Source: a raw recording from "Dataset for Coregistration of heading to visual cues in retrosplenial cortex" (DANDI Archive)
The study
Awake mice are head-fixed under a two-photon microscope in an air-floated circular chamber with visual cues on its wall. A motor turns the chamber and the mouse walks along with the floor, so its heading relative to the cues changes while its head stays still. The authors ask how retrosplenial cortex aligns the sense of heading with visual landmarks.

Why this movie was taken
It is one of many recordings across mice, cue conditions and imaged cells or axons, not chosen for what it shows. This is male mouse SKKS088 in a 'light fade' session; whether lights were on here is not recorded. Excitatory neuron cell bodies and neuropil in retrosplenial cortex express GCaMP6s (Slc17a7-Cre; brighter when a neuron fires). One grayscale panel, 1.82 µm pixels, about 690 µm across. The clip lasts 53.7 s: 180 frames, about 0.3 s apart, each averaging 3 raw frames, which blurs fast events. Pixels are binned 2x2 and lightly smoothed; contrast is fixed; motion and bleaching are uncorrected. Chamber still 0 to 3.8 s (heading about 25 degrees), then turning at about 19 degrees/s to the end; full turns completed at 22.4 and 41.1 s.

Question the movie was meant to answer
Does the fluorescence of individual cells or neuropil vary with chamber movement or with heading, and does any pattern repeat between turns?

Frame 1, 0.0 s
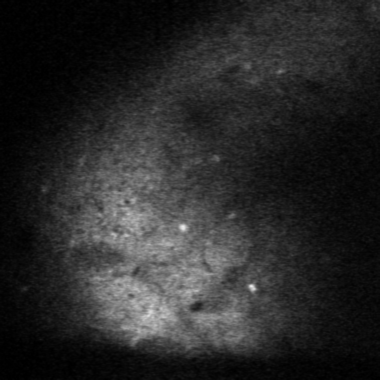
Excitatory neurons of retrosplenial cortex lie here in a dense mesh of their own dendrites and axons, the neuropil. GCaMP6s brightens when spikes open voltage-gated calcium channels and calcium binds the sensor. Because it decays over a second or more, each frame reports recent rather than instantaneous firing. In other work, retrosplenial cortex combines head-direction input from the anterior thalamus with visual and self-motion input, and some of its cells fire around a preferred heading. Rotating the chamber sweeps the mouse through headings while its head stays fixed. A heading-tuned cell should brighten once per turn at the same angle, whereas a movement-driven signal should change when rotation begins.

At this moment the chamber is still, at about 25 degrees. Diffuse neuropil supplies most of the signal, strongest in one broad region, and few somata stand out. Two compact, roughly soma-sized bodies, about 15 µm across, are far brighter than their surroundings; they may be active, or cells with persistently high calcium or sensor levels, which one frame cannot separate. Small dark gaps are probably vessels or unlabelled cell bodies, and the broader dark bands probably shadows of overlying vessels. Uneven expression, depth and illumination also shape this pattern, so activity must be judged by change over time.

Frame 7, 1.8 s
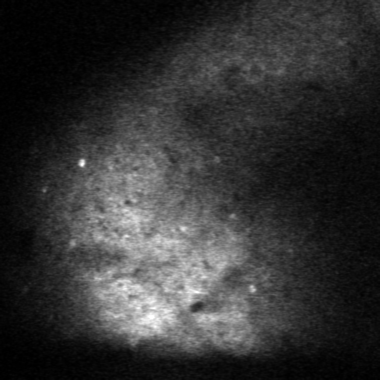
Individual neurons are switching activity on and off while the chamber is still at about 25 degrees, so neither rotation nor a change of heading explains it. The two cells that were bright at the start dim steadily, by roughly 40 to 45% at 1.8 s; the central one barely stands out from the neuropil, while the one beside the dark band is still distinct. That fits calcium clearing and GCaMP6s releasing it after a burst, and argues against persistently high calcium or sensor levels. A third cell, at the edge of the bright neuropil and only faint before, flares between 0.3 and 0.6 s and is still bright at 1.8 s, so it probably keeps spiking, though slow sensor decay also prolongs the signal.

At 1.8 s the neuropil brightens by nearly a fifth within 0.3 s, by about the same fraction in bright and dim tissue. This may be a shared rise in local dendritic and axonal activity, perhaps tied to arousal or a body movement, but fine texture shifts too, so a small change in imaging depth could contribute.

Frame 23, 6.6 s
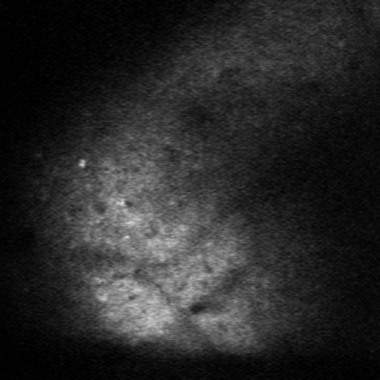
The neuropil's signal rises and then falls around the start of rotation, but the rise does not wait for the chamber. The neuropil has been raised since 1.8 s and climbs again at 3.3 s, before movement begins at 3.8 s. It gains a further 13% or so by 4.2 s, its highest level so far, stays high through 5.7 s and drops by about a third by 6.6 s. Rotation onset may add to the rise, but a similar step came while the chamber was still, so an arousal or posture change could drive both. The fall dims bright and dim tissue by the same fraction and takes about 0.6 s to go halfway, close to the half-decay of GCaMP6s transients in other transgenic mice (0.36 to 0.65 s; PMC4177405). Shared activity ending would explain that without a large tissue movement.

The edge neuron peaks near 3.3 s, still before rotation, and declines slowly to about half by 6.6 s, most likely as its spiking wanes. It could prefer headings near the start, but it was faint at that same heading at 0 s, so heading alone does not explain it. Its return near 22.4 s would be the test.

A small bright structure, perhaps part of a soma, flares beside a dark gap at 5.7 s and weakens by 6.6 s; one brief event cannot show tuning.

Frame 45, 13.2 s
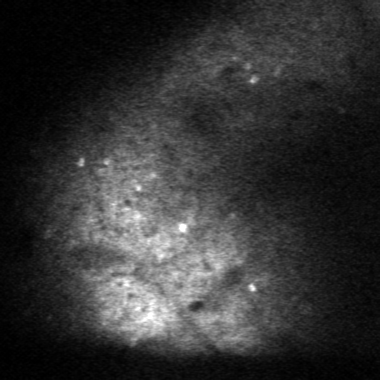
Retrosplenial neurons go through a quiet spell and then become active together, although the chamber turns at constant speed throughout, so rotation alone explains neither phase. The neuropil dims to its lowest level at about 9 to 10 s, interrupted by one brief rise at 7.2 s as the tissue slips 3 to 4 µm sideways, probably with a posture change. A cell near the middle of the bright neuropil switches on between 9.9 and 10.5 s, and the one beside the dark band starts with it, then strengthens at 11.7 to 12.0 s. The neuropil surges by about 30% at 11.7 s, subsides by 12.6 s and surges again at 13.2 s, when several more somata join, after roughly 180 degrees of turning.

Staggered cell onsets and two broad neuropil pulses suggest real population activity, probably from shared input or arousal; the dark gaps keep their positions at both pulses, making a depth shift a weaker explanation.

The edge neuron, still bright at 7.8 s, fades by 11.1 s and returns at 13.2 s, about 180 degrees from its first flare, which argues against one narrow preferred heading. Heading tuning in the others would predict their return near 29 to 32 s.

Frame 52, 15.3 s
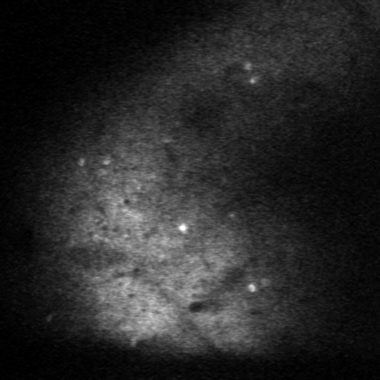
The shared activity subsides while a few neurons stay active, so individual cells are separating from the population signal. The neuropil dims by 13.8 s, surges once more at 14.4 s to at least its 13.2 s level, then falls through 15.3 s although the chamber turns steadily. With the pulse at 11.7 s this makes three in under 3 s, about 50 degrees of heading, which looks more like fluctuating shared input or arousal than a response to rotation or to one heading. Slight changes around the dark gaps leave room for some tissue movement.

The central neuron and the one beside the dark band remain bright throughout. The central cell has now been bright for about 5 s, nearly 100 degrees of turning, probably sustained by repeated spiking since GCaMP6s decay alone should have dimmed it. Broad heading tuning would fit, but so would a long burst unrelated to heading.

Other cells are briefer: a small one in the upper neuropil loses about half its signal by 14.4 s, as its burst probably ends, and the edge neuron is weaker by 15.3 s.

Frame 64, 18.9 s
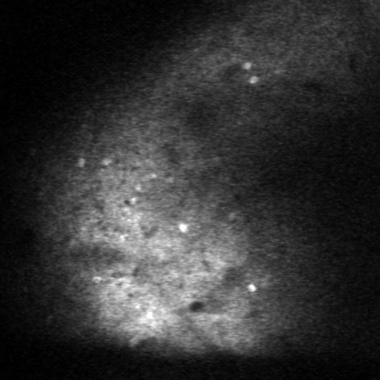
Retrosplenial neurons pass through a second lull and are then abruptly active together again, still within the first turn. The neuropil dims until about 18.3 s, then brightens by nearly 40% by 18.9 s, when many small somata or processes in its upper part light up with it. This comes under 6 s, or about 110 degrees, after the 13.2 s surge, and some of the same upper-neuropil bodies take part in both, so one preferred heading does not explain them; recurring shared input or arousal fits better. The tissue hardly moves sideways and its texture changes little, so a depth shift is probably a minor part of this.

The edge neuron and its neighbour on the outer flank fade by about 17 s and return in the surge only about 70 degrees after they were last bright, again unlike narrow tuning.

The central neuron and the one beside the dark band stay bright through the lull. Their joint dip at 17.1 s reverses within 0.6 s and could be movement or a shared lapse in firing. The central cell does not brighten with the surge, so its firing is not simply that of the population. Its signal now spans about 165 degrees, so if it is heading-tuned, the tuning is very broad. A heading-locked surge would recur near 37.5 s.

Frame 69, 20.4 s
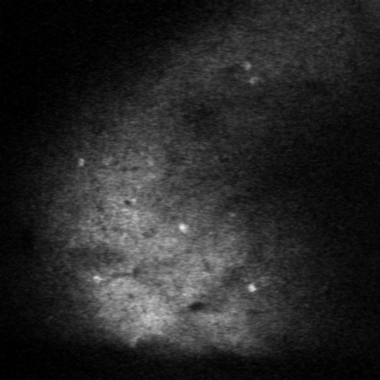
The shared surge ends, and the population signal decays over about 1.5 s while the chamber turns a further 29 degrees or so. The neuropil dims step by step from 18.9 to 20.4 s, more slowly than it rose. That asymmetry is expected when firing falls and GCaMP6s slowly releases calcium, so it favours real activity over a depth shift alone. Most of the small bright bodies in the upper neuropil fade by 19.8 s, suggesting they fired mainly during the surge.

Individual neurons again diverge from the population. A small cell at the outer edge of the lower neuropil, which lit up with the surge, keeps brightening to a peak at 19.8 s as its surroundings dim, probably through continued spiking. Of the two neighbours on the upper outer flank, the edge neuron stays bright while the other nearly vanishes.

The central neuron and the one beside the dark band are still bright but dim together by 20.4 s. Their bursts may be ending, but the nearby dark gap changes shape, so movement could contribute.

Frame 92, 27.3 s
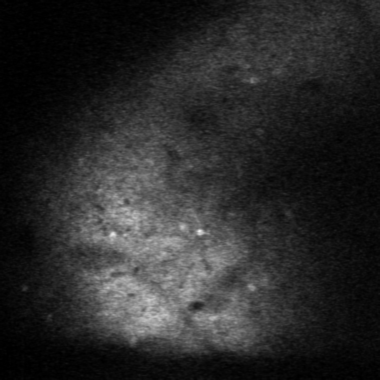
Retrosplenial neuropil gives one more surge, of about a fifth, at 21.9 s, and activity then passes from the long-bursting neurons to other cells. An upper-neuropil cell switches on with the surge within 0.3 s, stays bright until about 25 s and fades. The central neuron and its partner beside the dark band stay bright through 24.9 s, dim by 26.1 s and are faint by 27.6 s, although the neuropil keeps its brightness. The central cell's burst thus lasted about 15 s, or nearly 290 degrees, too broad for a narrow preferred heading.

By 27.3 s two other cells have lit up, one beside the central neuron with thin processes, probably dendrites filled with calcium by spiking. It appears as the tissue slips about 4 µm sideways at 26.4 to 27.0 s, but stays bright after the tissue returns, so firing is the better explanation.

The edge neuron gives no strong flare at the start heading near 22.4 s: it has been moderately bright since the 18.9 s surge, rises slightly with the one at 21.9 s, to under 40% of its first peak, and fades by about 25 s. That is at most a weak return, tied as closely to the shared surges as to heading.

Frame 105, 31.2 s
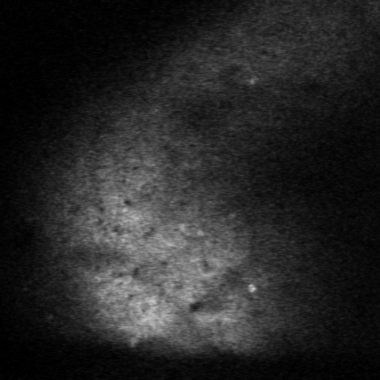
Individual retrosplenial neurons hand activity on without a shared surge, as the chamber sweeps about 75 degrees and the neuropil stays nearly level. The cell in the bright neuropil's outer part peaks at 27.6 to 27.9 s and is largely gone by 29.4 s, a short burst followed by sensor decay. The process-bearing cell weakens at 29.4 s, recovers slightly at 30.0 s and is down to about 40% of its peak by 31.2 s. The dip may be movement, but its final fading probably reflects less spiking: the dark gap below has a similar outline at 28.5 s, when the cell was bright.

The long-bursting cell beside the dark band climbs again from about 29 s and shines by 31.2 s, near the heading where it first brightened in the previous turn. This is the first hint of a repeat between turns, but one return, at roughly two-thirds of its earlier brightness, cannot establish tuning. The central neuron recovers a little over the same seconds but stays under half its burst level, so the pair still rise and fall together, unequally. An upper cell stays visible throughout, showing no heading preference over this arc.

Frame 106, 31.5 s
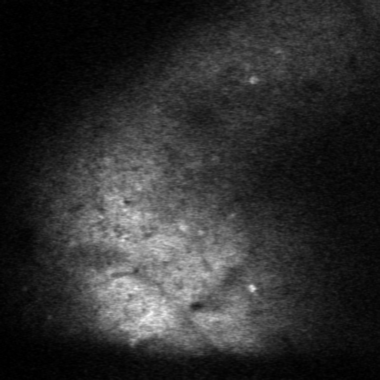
Retrosplenial neuropil brightens by about a quarter within 0.3 s, or about 6 degrees of turning, after nearly 10 s without a surge. Many axons and dendrites firing together could raise GCaMP6s this fast. The timing is close to one turn after the 13.2 s surge, within about 10 degrees of the same heading, as heading locking would predict, but also as recurring arousal would allow by chance. The rise would need to fade slowly, and other surges to recur too, before it counts as a repeat.

Movement is a weak alternative here. The tissue shifts less than 1 µm sideways, and a thin dark segment beside a small dark gap, about 45 µm long and probably a capillary, was already faintly visible in earlier frames and only looks crisper as its surroundings brighten. A small change in depth cannot be excluded.

Several small bodies brighten with the neuropil, including one in the upper-middle neuropil and the upper cell, which gains more than its surroundings and so probably fires too. The cell beside the dark band stays bright, supporting continued firing, and the central neuron strengthens slightly.

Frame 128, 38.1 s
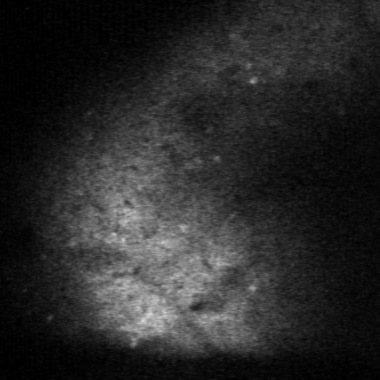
The retrosplenial population surges twice more and then falls quiet as the chamber turns another 127 degrees or so. The 31.5 s rise peaks at 31.8 s, near the heading of the 13.2 s surge, and fades within about a second, as GCaMP6s would after a shared burst. A larger surge follows at 33.9 to 34.2 s, almost half above the level just before it, and is over by 35.1 s. It falls about 20 degrees past the heading of the 14.4 s pulse, so the two surges loosely echo the first-turn pair at twice its spacing; strict heading locking would keep the spacing. The neuropil is low from 36.0 to 38.1 s, across the 37.5 s return predicted from 18.9 s.

Two compact upper-neuropil cells flare with the 34.2 s surge and weaken by 36.0 s; one of them also fired at 13.2 s and 31.8 s. The cell beside the dark band stays bright through 34.8 s, then dims by 36.0 s: its onset roughly recurred but its burst ended far sooner, weakening the hint of tuning.

A small outlying cell is brighter from 36.0 s; it lies about 110 µm from the one active at 19.8 s, which stays dim, so this is no repeat. The upper cell remains bright across headings.

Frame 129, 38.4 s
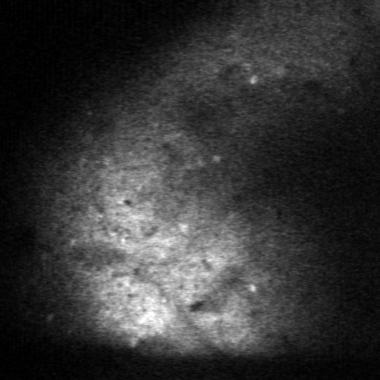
Retrosplenial neuropil brightens broadly within 0.3 s, about 6 degrees of turning, probably through a burst of shared activity. It gains a little over a third, by nearly the same fraction in bright and dim tissue, so the same kind of input probably reaches neuropil across the whole field. GCaMP6s can rise this fast when many axons and dendrites fire together. The main dark gaps keep their places and the tissue shifts well under 1 µm sideways, arguing against a large displacement; small dark profiles, probably unlabelled somata or capillaries, become crisper, partly because their surroundings are brighter.

The cell beside the dark band also brightens, though hardly more than the neuropil around it.

This rise comes about 0.9 s, or 17 degrees, after the 37.5 s return predicted from the 18.9 s surge. Rough heading locking is therefore possible, but with surges this frequent a near match is also likely by chance, and one return cannot separate it from recurring arousal. A decay over the next second or two would favour activity.

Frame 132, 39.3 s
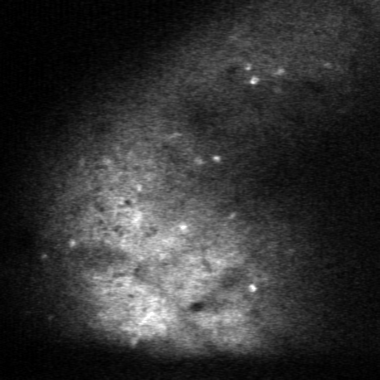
Scattered retrosplenial neurons keep brightening as the shared neuropil signal subsides. The neuropil peaks at 38.7 s, then dims stepwise by 39.0 and 39.3 s. This is the beginning of the gradual decay expected of GCaMP6s after a burst, so it favours real shared activity at 38.4 s, though the interval is short.

Several cells brighten at 38.7 s and remain bright at 39.3 s: the compact cell flanking the dark band, still climbing, the mid-neuropil cell at the position of the early long burst, one at the neuropil's upper border, and a cluster in the dim outer tissue. Continued spiking probably sustains them; calcium also tends to rise and clear more slowly in somata than in thin processes. A round dark profile near the dark-band cell is clear only at 39.0 s, so slight movement cannot be excluded, but the main gaps hold their places.

The group only partly repeats the 18.9 s surge, about one turn earlier: two upper cells joined both, but the bright compact cell at the neuropil's upper border was faint then. A different mix of cells at a similar heading favours recurring shared input over one fixed heading response.

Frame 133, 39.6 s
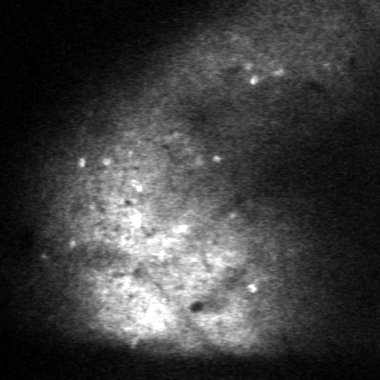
Retrosplenial neuropil surges again within 0.3 s, about 6 degrees of turning, cutting short the decay that had begun by 39.3 s and reaching its highest level yet. The rise is near 30% across the field, while bright cells in the outer tissue barely change, so it is not a uniform gain in signal. Shared input to many axons and dendrites could raise GCaMP6s this fast. The main dark gap keeps its place and nearly its size and the tissue hardly moves sideways, so a depth shift is probably minor.

Two cells on the upper outer flank brighten: the edge neuron about fourfold, from barely visible, and its neighbour nearly twofold. New bright bodies appear beside the mid-neuropil cell and the one in the upper neuropil; neighbours firing together, or cells moving into focus, would both explain this.

Two pulses about 1.2 s apart resemble the pair at 13.2 and 14.4 s. One turn earlier, near 20.9 s, the population was low, and its next surge, at 21.9 s, came about 20 degrees further on. The 38.4 s surge was late by a similar angle relative to 18.9 s and this one is early, which favours fluctuating shared input or arousal over precise heading locking.

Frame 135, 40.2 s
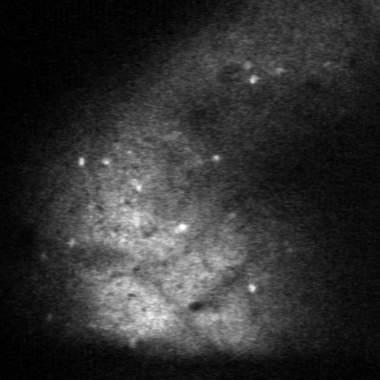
The second pulse of shared activity subsides while a few retrosplenial neurons stay bright. The neuropil dims in two steps across 39.9 and 40.2 s, about 11 degrees of turning, in bright and dim tissue alike. The excess over baseline halves in about half a second, within the half-decay reported for GCaMP6s in other transgenic mice (0.36 to 0.65 s; PMC4177405), so firing that ends abruptly and calcium leaving the sensor can explain the fall without movement in depth. The dark strip running from the main gap becomes clearer, so a small shift cannot be excluded.

The bright body beside the mid-neuropil cell loses about 40% within 0.3 s, and one beside the upper-neuropil cell also weakens. That is quick for somatic calcium, so thin processes, overlying neuropil or brief movement into focus may account for part of it.

The mid-neuropil cell, the dark-band flank cell and the two upper outer-flank cells still stand out, probably through continued spiking or slow somatic clearance; the edge neuron peaks only at 39.9 s, after the neuropil. Persistence across such a small arc says little about heading tuning.

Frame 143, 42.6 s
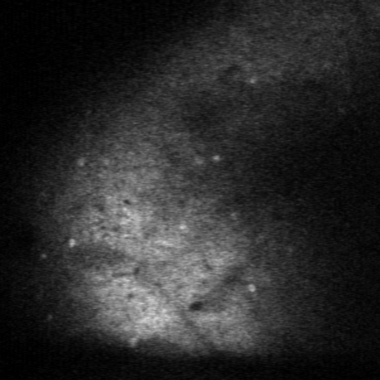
Retrosplenial neurons wind down after the paired surges, as the chamber completes its second turn at 41.1 s and continues about 28 degrees past the start heading. The mid-neuropil cell fades in steps over roughly 2 s, while the upper-neuropil, outlying and upper outer-flank cells dim too. This slow decline fits reduced spiking and gradual GCaMP6s decay, supporting real activity in at least some of them. The main dark gap keeps its place, though small outline changes leave some room for movement in depth. The dark-band flank cell dims but still stands out, so it may be spiking at a lower rate.

One cell on the lower outer flank, bright during the surges and dimmer by 41.1 s, strengthens again to 42.6 s, probably through its own spiking. It lies about 150 µm from the edge neuron, so it is not a return of that cell.

The edge neuron itself was brightest at 39.9 s, almost exactly at the start heading, and fades to a third by 42.6 s. It was also bright at this heading at the outset and weakly near 21.9 s, but it joined the 13.2 s surge about 180 degrees away and follows the shared rises, so heading preference is at most weak. The neuropil shows no surge between 40.5 and 42.6 s.

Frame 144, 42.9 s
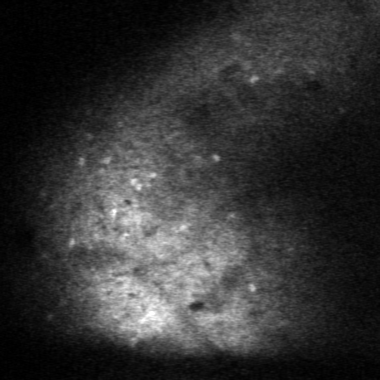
Retrosplenial neuropil brightens again within 0.3 s, about 6 degrees of turning, by roughly a quarter, and a group of small bodies in its upper part lights up with it. Three lie close together, and an elongated one sits below them near a small dark gap. They brighten several-fold while the neuropil gains far less, so shared input making neighbouring neurons and processes fire together is the likeliest cause. The tissue also slips about 1 µm sideways and the dark band becomes a rounder patch, while the main dark gap holds its place, so movement into focus may add to some of the new bodies; those that fade slowly would be the convincing ones.

At least one of the three also fired in the 13.2 and 18.9 s surges, at headings roughly 145 and 100 degrees away. That favours recurring shared input or arousal over heading. The lower outer-flank cell dims slightly but stays distinct, so its firing probably does not follow the group's.

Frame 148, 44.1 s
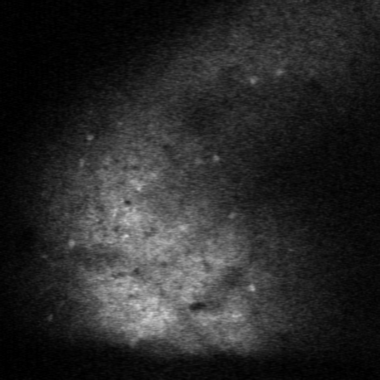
The burst in the upper neuropil winds down over about 1.2 s as the chamber turns another 23 degrees, and its course supports real firing. The neuropil is still bright at 43.2 s, then dims in steps to 44.1 s, a slow decline expected as firing falls and GCaMP6s releases calcium. The dark band, rounded at 42.9 s, lengthens and then rounds again at 43.8 s, so the plane wobbles. Between those two similar views, the neuropil and most of the clustered bodies have dimmed, so movement alone does not explain the fall.

A small cell below the elongated body peaks later, at 43.2 to 43.5 s, then fades, probably a short burst of its own. An upper outer-flank cell appears at 43.5 s and fades more slowly than the neuropil, and the dark-band flank cell stays visible. One turn earlier, an upper-neuropil cell fired from 21.9 to about 25 s; it lies some 30 to 40 µm from the active bodies and stays dark now, so the group's firing does not repeat it.

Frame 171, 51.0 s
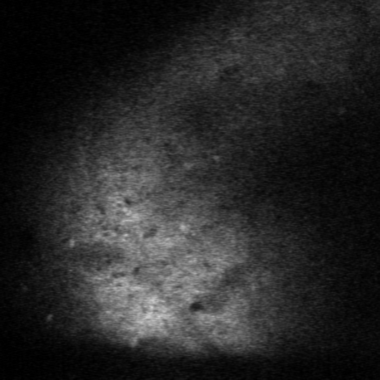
Retrosplenial neurons settle into a quiet spell as the chamber turns a further 130 degrees or so. The neuropil recovers slightly at about 45 s, dims by 47.4 s and stays low through 51.0 s. The 13.2 s surge had a rough successor near 31.8 s; locked to heading, it should have returned near 50.6 s, but none appears, which again favours shared input or arousal.

The upper outer-flank and outlying cells fade mostly by 48.6 s. The plane still wobbles, but the main dark gap looks similar at 44.1 and 48.6 s, so falling activity probably explains much of this. The dark-band flank cell holds until 48.6 s, weakens, and is lost by 51.0 s. It shone from 31.2 to 34.8 s, and it has not returned as those headings begin to come round, weakening that hint of tuning.

A small cell outside the lower neuropil does the opposite: it strengthens while the population quietens and is at its brightest at 48.6 s, so its firing is independent of the shared signal. The mid-neuropil cell flickers at a low level, clearest near 45 and 50 s, which does not suggest narrow tuning.

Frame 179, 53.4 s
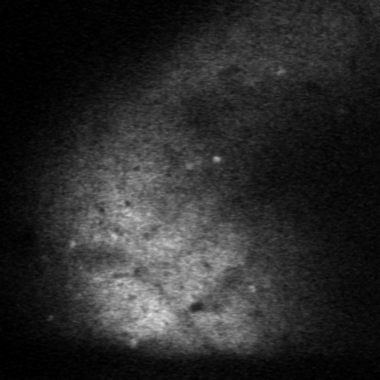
Individual retrosplenial neurons become active again without a population surge, as the chamber turns another 46 degrees or so and the neuropil stays nearly level. A compact cell in the dim tissue beyond the upper neuropil strengthens in steps from 51.3 s and is brightest by 53.1 to 53.4 s; another farther out is clearer by 53.1 s. The plane wobbles, but the main dark gap and nearby texture look alike at 51.0 and 52.5 s, and the compact cell is brighter in the later view, so spiking probably contributes. The same cell was moderately bright at these headings one turn earlier, around 32.6 to 34.7 s, but silent there in the first turn and brightest at a different heading, near 39 s, so this is a weak repeat at best.

The mid-neuropil cell and the small cell outside the lower neuropil weaken by 53.1 s. The dark-band flank cell recovers slightly by then, to about half its level from 31.2 to 34.8 s, too weak and too late to count as a return of that burst. With barely two and a half turns, no repeat here is secure.

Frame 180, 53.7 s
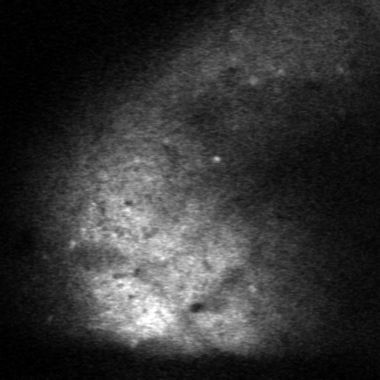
Retrosplenial neuropil brightens broadly within the last 0.3 s, about 6 degrees of turning, ending the quiet spell. It gains a little under 30%, by about the same fraction in bright and dim tissue, and the main dark gap keeps its place, so a burst of shared input to many axons and dendrites probably drives it. Some depth movement may accompany it: a faint body beside the compact cell vanishes faster than GCaMP6s usually clears, two others appear in the dim outer tissue, and small dark profiles change outline. The compact cell itself holds steady, so its activity does not follow the neuropil and the rise is not a gain change. The clip ends before a slow decay could confirm firing.

One turn earlier, near 35.0 s, the neuropil was just subsiding from its 34.2 s surge, about 15 degrees short of this heading; two turns earlier, near 16.4 s, it was in a lull, 2 s after the 14.4 s pulse. That is a loose match to one turn and a poor one to the other, so fluctuating arousal or input remains likelier than heading or steady rotation. Across the movie, cells and neuropil clearly fluctuate, but no pattern repeats convincingly at the same heading between turns.

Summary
Retrosplenial excitatory neurons fire within a mesh of their own dendrites and axons. Spiking admits calcium, and GCaMP6s reports it with slow decay. While the chamber was still, two bright neurons faded and another flared; the neuropil rose at 1.8 s and again at 3.3 s, before rotation began at 3.8 s, and was high until about 5.7 s. During steady turning, the population alternated between lulls and brief shared surges, at about 11.7, 13.2, 14.4, 18.9, 21.9, 31.8, 34.2, 38.4, 39.6 and 42.9 s, with another rise at 53.7 s. Most rose within 0.3 to 0.6 s and halved in about 0.6 s, in bright and dim tissue alike, with little sideways movement, so shared input or arousal probably drove them. Individual neurons followed their own courses: the central cell and the one beside the dark band stayed bright from about 10 to 25 s, then other cells fired in turn. Clear sideways slips of 3 to 4 µm came near 7 to 8 s and 26.7 s; small depth changes cannot be excluded.

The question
The movie answers partly. Cells and neuropil clearly fluctuate, but not in step with movement: neuropil rose before rotation, and surges and lulls both occurred at constant speed. A further 13% rise by 4.2 s could be a rotation-onset response, but one onset cannot show it. Heading locking is not convincing. Compared exactly one turn apart (18.6 s), the neuropil is uncorrelated (r about 0). The 13.2 s surge had a near match at 31.8 s, but none came near 50.6 s; the 18.9 s surge had a successor about 17 degrees late, at 38.4 s, and the 21.9 s surge one about 20 degrees early, at 39.6 s. The central cell's first burst spanned nearly 290 degrees, and it was much fainter at most of those headings a turn later. The edge neuron was bright near the start heading at the outset, weakly near 22 s and again at 39.9 s, but also at 13.2 s, about 180 degrees away. Under three turns, one still baseline, unknown lighting and uncorrected movement leave weak tuning possible.

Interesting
1. Some neurons share a slow course that ignores the surges. The central neuron and the one beside the dark band, about 170 µm apart, rise and fall together through the movie (r = 0.85), and an upper cell about 400 µm from the latter follows too (r = 0.87 with it), though none tracks the neuropil (r below 0.2). The edge neuron and its neighbour follow the surges instead (r above 0.6). Shared input or a slow network state could link the first group. Confidence is moderate for co-activity, low for cause, since slow signals give few independent events. Longer recordings could test it; holographic stimulation could test coupling.

2. Two upper neighbours, about 27 µm apart, were both bright at 18.9 s, but mainly one was at 38.1 s, within about 10 degrees of the same heading. Neighbours may receive different inputs, and one may be weakly heading-tuned. Confidence is low; many turns in both directions, with cues shifted, would test it.

3. Surges recur best not at one turn but about 20 degrees beyond it: the neuropil's correlation with itself peaks near 19.8 s (r = 0.5; 14.4, 34.2 and 53.7 s; 18.9 and 38.7 s). Chance, paced arousal, or a heading sense drifting against the cues could produce this. Confidence is low, as the lag was chosen after the fact. The surges are also large, up to two-thirds above the median, against about one-seventh in a companion clip of what appears to be the same field, probably at another depth. Abnormal synchronous events occur in some GCaMP6 lines (PMC5604087), though rarely or never in the Slc17a7-Cre lines tested there. Field potentials, with pupil and limb tracking and a calcium-insensitive reference, would separate these.

